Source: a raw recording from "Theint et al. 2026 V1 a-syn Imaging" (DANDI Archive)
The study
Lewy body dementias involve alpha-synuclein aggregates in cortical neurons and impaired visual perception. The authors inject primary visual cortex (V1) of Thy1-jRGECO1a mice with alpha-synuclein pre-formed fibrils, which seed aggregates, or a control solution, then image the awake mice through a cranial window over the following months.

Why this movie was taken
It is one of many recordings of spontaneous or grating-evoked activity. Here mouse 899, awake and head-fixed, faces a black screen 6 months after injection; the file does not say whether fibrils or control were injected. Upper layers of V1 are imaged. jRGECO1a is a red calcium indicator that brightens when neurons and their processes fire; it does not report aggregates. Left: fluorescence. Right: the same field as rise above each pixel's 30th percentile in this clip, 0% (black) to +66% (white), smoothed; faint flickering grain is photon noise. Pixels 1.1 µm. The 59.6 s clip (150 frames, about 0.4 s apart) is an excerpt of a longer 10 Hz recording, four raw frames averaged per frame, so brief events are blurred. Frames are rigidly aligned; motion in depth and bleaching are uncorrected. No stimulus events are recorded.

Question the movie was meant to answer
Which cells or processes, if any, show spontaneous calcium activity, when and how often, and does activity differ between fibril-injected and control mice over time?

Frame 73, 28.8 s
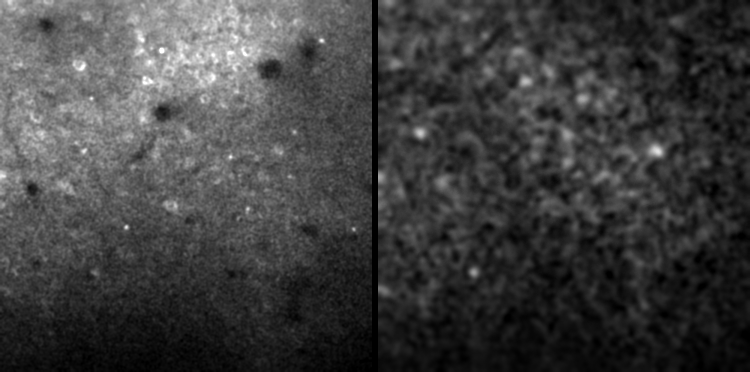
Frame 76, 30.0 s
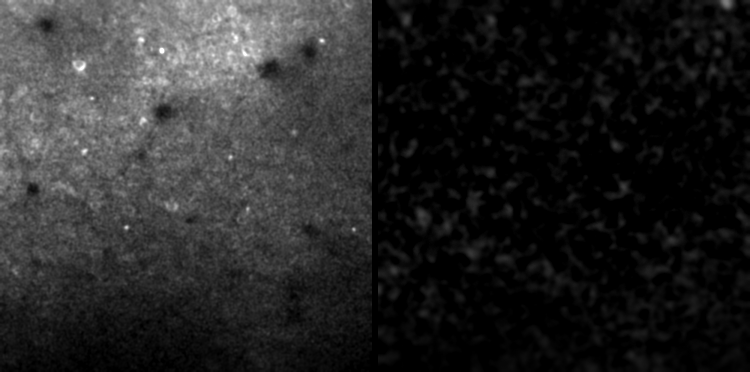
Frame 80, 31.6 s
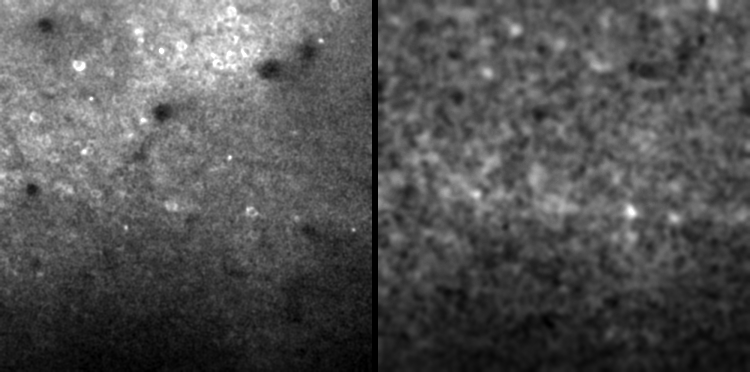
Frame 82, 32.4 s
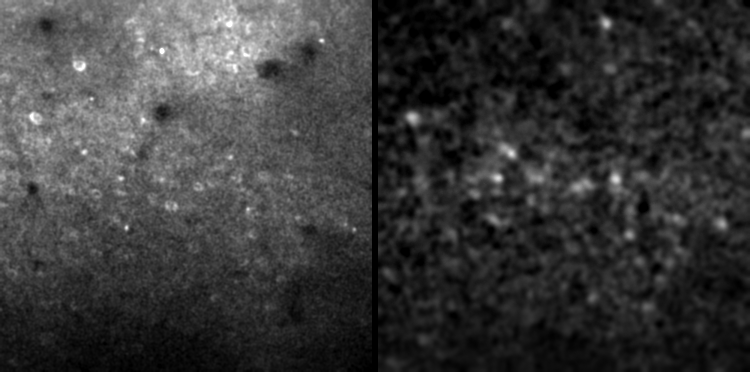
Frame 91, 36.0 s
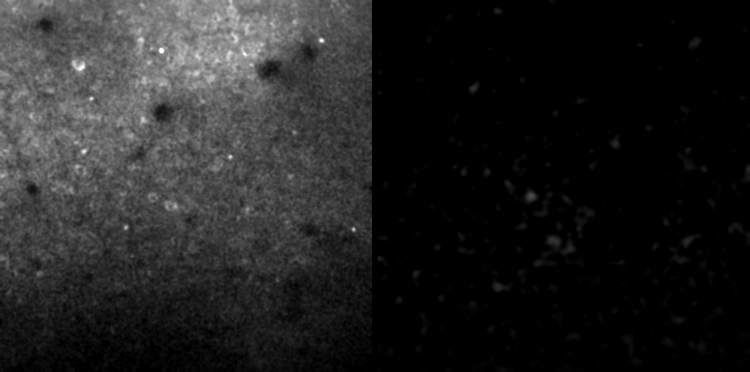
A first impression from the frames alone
Near-synchronous belt of neurons, with members that also act alone. Seen: at 32.0 s several compact somata in one belt rise strongly within one 0.4 s step. Signals at apparently the same places were raised separately at other times: one belt cell at 16.8 and 42.4 s, another at 6.8 s. This weakens the idea that they are visible only during an unusual shift at 32.0 s. Inference: spatially restricted shared input may have briefly synchronised neurons that usually act separately. The rival is movement during part of the scan, since the belt runs roughly parallel to the image rows and several rings appear with it.

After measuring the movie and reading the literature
Nine visual neurons brighten nearly together, once
In an awake mouse facing a dark screen, nine nerve cells in one part of visual cortex brightened within about half a second, which looks like real firing and not movement, but it was seen once, and neither their timing nor their strip-like layout beat chance in the strictest tests.

Two tests the claim needs came out against it. A strip scan that uses no pre-chosen cells finds the layout ordinary: 7 of 11 bright spots in one strip, p=0.41, corrected 1.0 over 37 frames. When the event does not help to choose the cells, its 10 simultaneous onsets only equal the shuffle limit (p=0.08). A third test, row-wise timing in the single 10 Hz frames, could not be run.

What is seen is real. At 32.0 s, 9 of the 11 strongest spots lie in one part of the field and brighten by 30-70% after subtracting nearby tissue. One starts a frame earlier, and three neighbours follow two frames later. At other times 7 of the 9 reach a clear signal and 6 do so with no other member active, against 2 of 300 empty control places for the first measure. This supports the reader's point that most members also act alone.

Movement is unlikely. Strips of the image did not shift relative to one another, while deliberate shifts, even of a quarter of the light, were recovered. Stable bright points and vessels did not change together. The cells keep their shapes at other times and decay over several frames. Image correlation in the belt did fall to the lowest 1% in that frame, as newly bright cells would cause, and small focus shifts are not excluded.

The whole field brightened at the same time. With cells chosen from the whole clip, frame 81 had 14 onsets against a limit of 11, and three other frames had as many or more; that advantage disappears in the stricter test for all of them. Earlier alignment values were p=0.016, or 0.078 event-blind. The belt's excess of active cells, 16% against 5-6%, was the largest of the clip, but the belt was drawn after seeing it. Tissue signal in those rows was higher still in frame 92. Members were not correlated outside the event. Three of five other movies had some compact or narrow event at uncorrected p<0.05 among many frames tested.

Averaging four raw frames can make staggered onsets look simultaneous, and a one-minute excerpt can make a rare layout look special; neither would create the single-cell rises.

The best reading is ordinary spontaneous activity during a field-wide event. Its cause is untested. The nearest opened paper already describes coactive groups in spontaneous awake mouse visual cortex; only the unproven strip layout would be new. The source paper could not be read, and the injection is unknown, so nothing here bears on synuclein.

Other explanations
1. Spatially restricted shared input, the reader's inference: about 6%. For: belt cell excess and slightly raised tissue signal between cells in frame 81. Against: strip scan corrected p=1.0, row-belt p=0.14-0.24, field-wide rise, one event; the tissue signal in the belt rows was higher in frame 92 than in frame 81 (4.4 against 3.4 SD; sliding band 5.8 against 4.9).
2. Movement during part of the scan: about 3%. Against: no strip-specific shift, with injected shifts recovered. Raw 10 Hz frames not available.
3. Focus shift: about 4%. Against: stable points and vessels steady, same shapes when active at other times and decay over several frames. Limit: weak sensitivity to small blur.
4. Recurrent ensemble: about 2%. Against: residual pairwise correlation 0.014 (p=0.24, 10 members) or -0.055 (p=0.96, 6 members) outside the event; at most 3 of the 9 active together again.
5. Fibril effect: cannot be judged; the injection is unknown.

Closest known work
Nearest: PMC8376248 (opened, passages): coactive layer 2/3 groups during spontaneous activity in awake mouse visual cortex, some transient, tested with circular shifts. Same: spontaneous coactivity in awake visual cortex. Differs: GCaMP6, blue screen, groups defined by recurrence; no belt in the passages read. PMC8643497 (opened, passages): after striatal fibrils, correlations in somatosensory cortex rose during whisking, not in stationary epochs; a group comparison in another area. PMC10015011 (opened, passages): more local voltage wave patterns in awake cortex, at cortex-wide scale. PMC4492006 (abstract only): awake firing organised as avalanches in rat superficial cortex. Left as new: only a strip-like layout in one event, which did not survive correction.

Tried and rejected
Strip-specific displacement: not found. Recurrent group: not supported. Belt alignment, event-blind and corrected: not significant. Synchrony, event-blind: p=0.08; the other high frames tested (15, 67, 92, 113, 102, 115, 83) also fail when their own event is left out, so the four-frame excess in a check partly reflects choosing cells by their events. Not runnable: row-wise timing in single 10 Hz frames, onset order within 0.4 s, link to face, eye or running, and recurrence over the full recording.

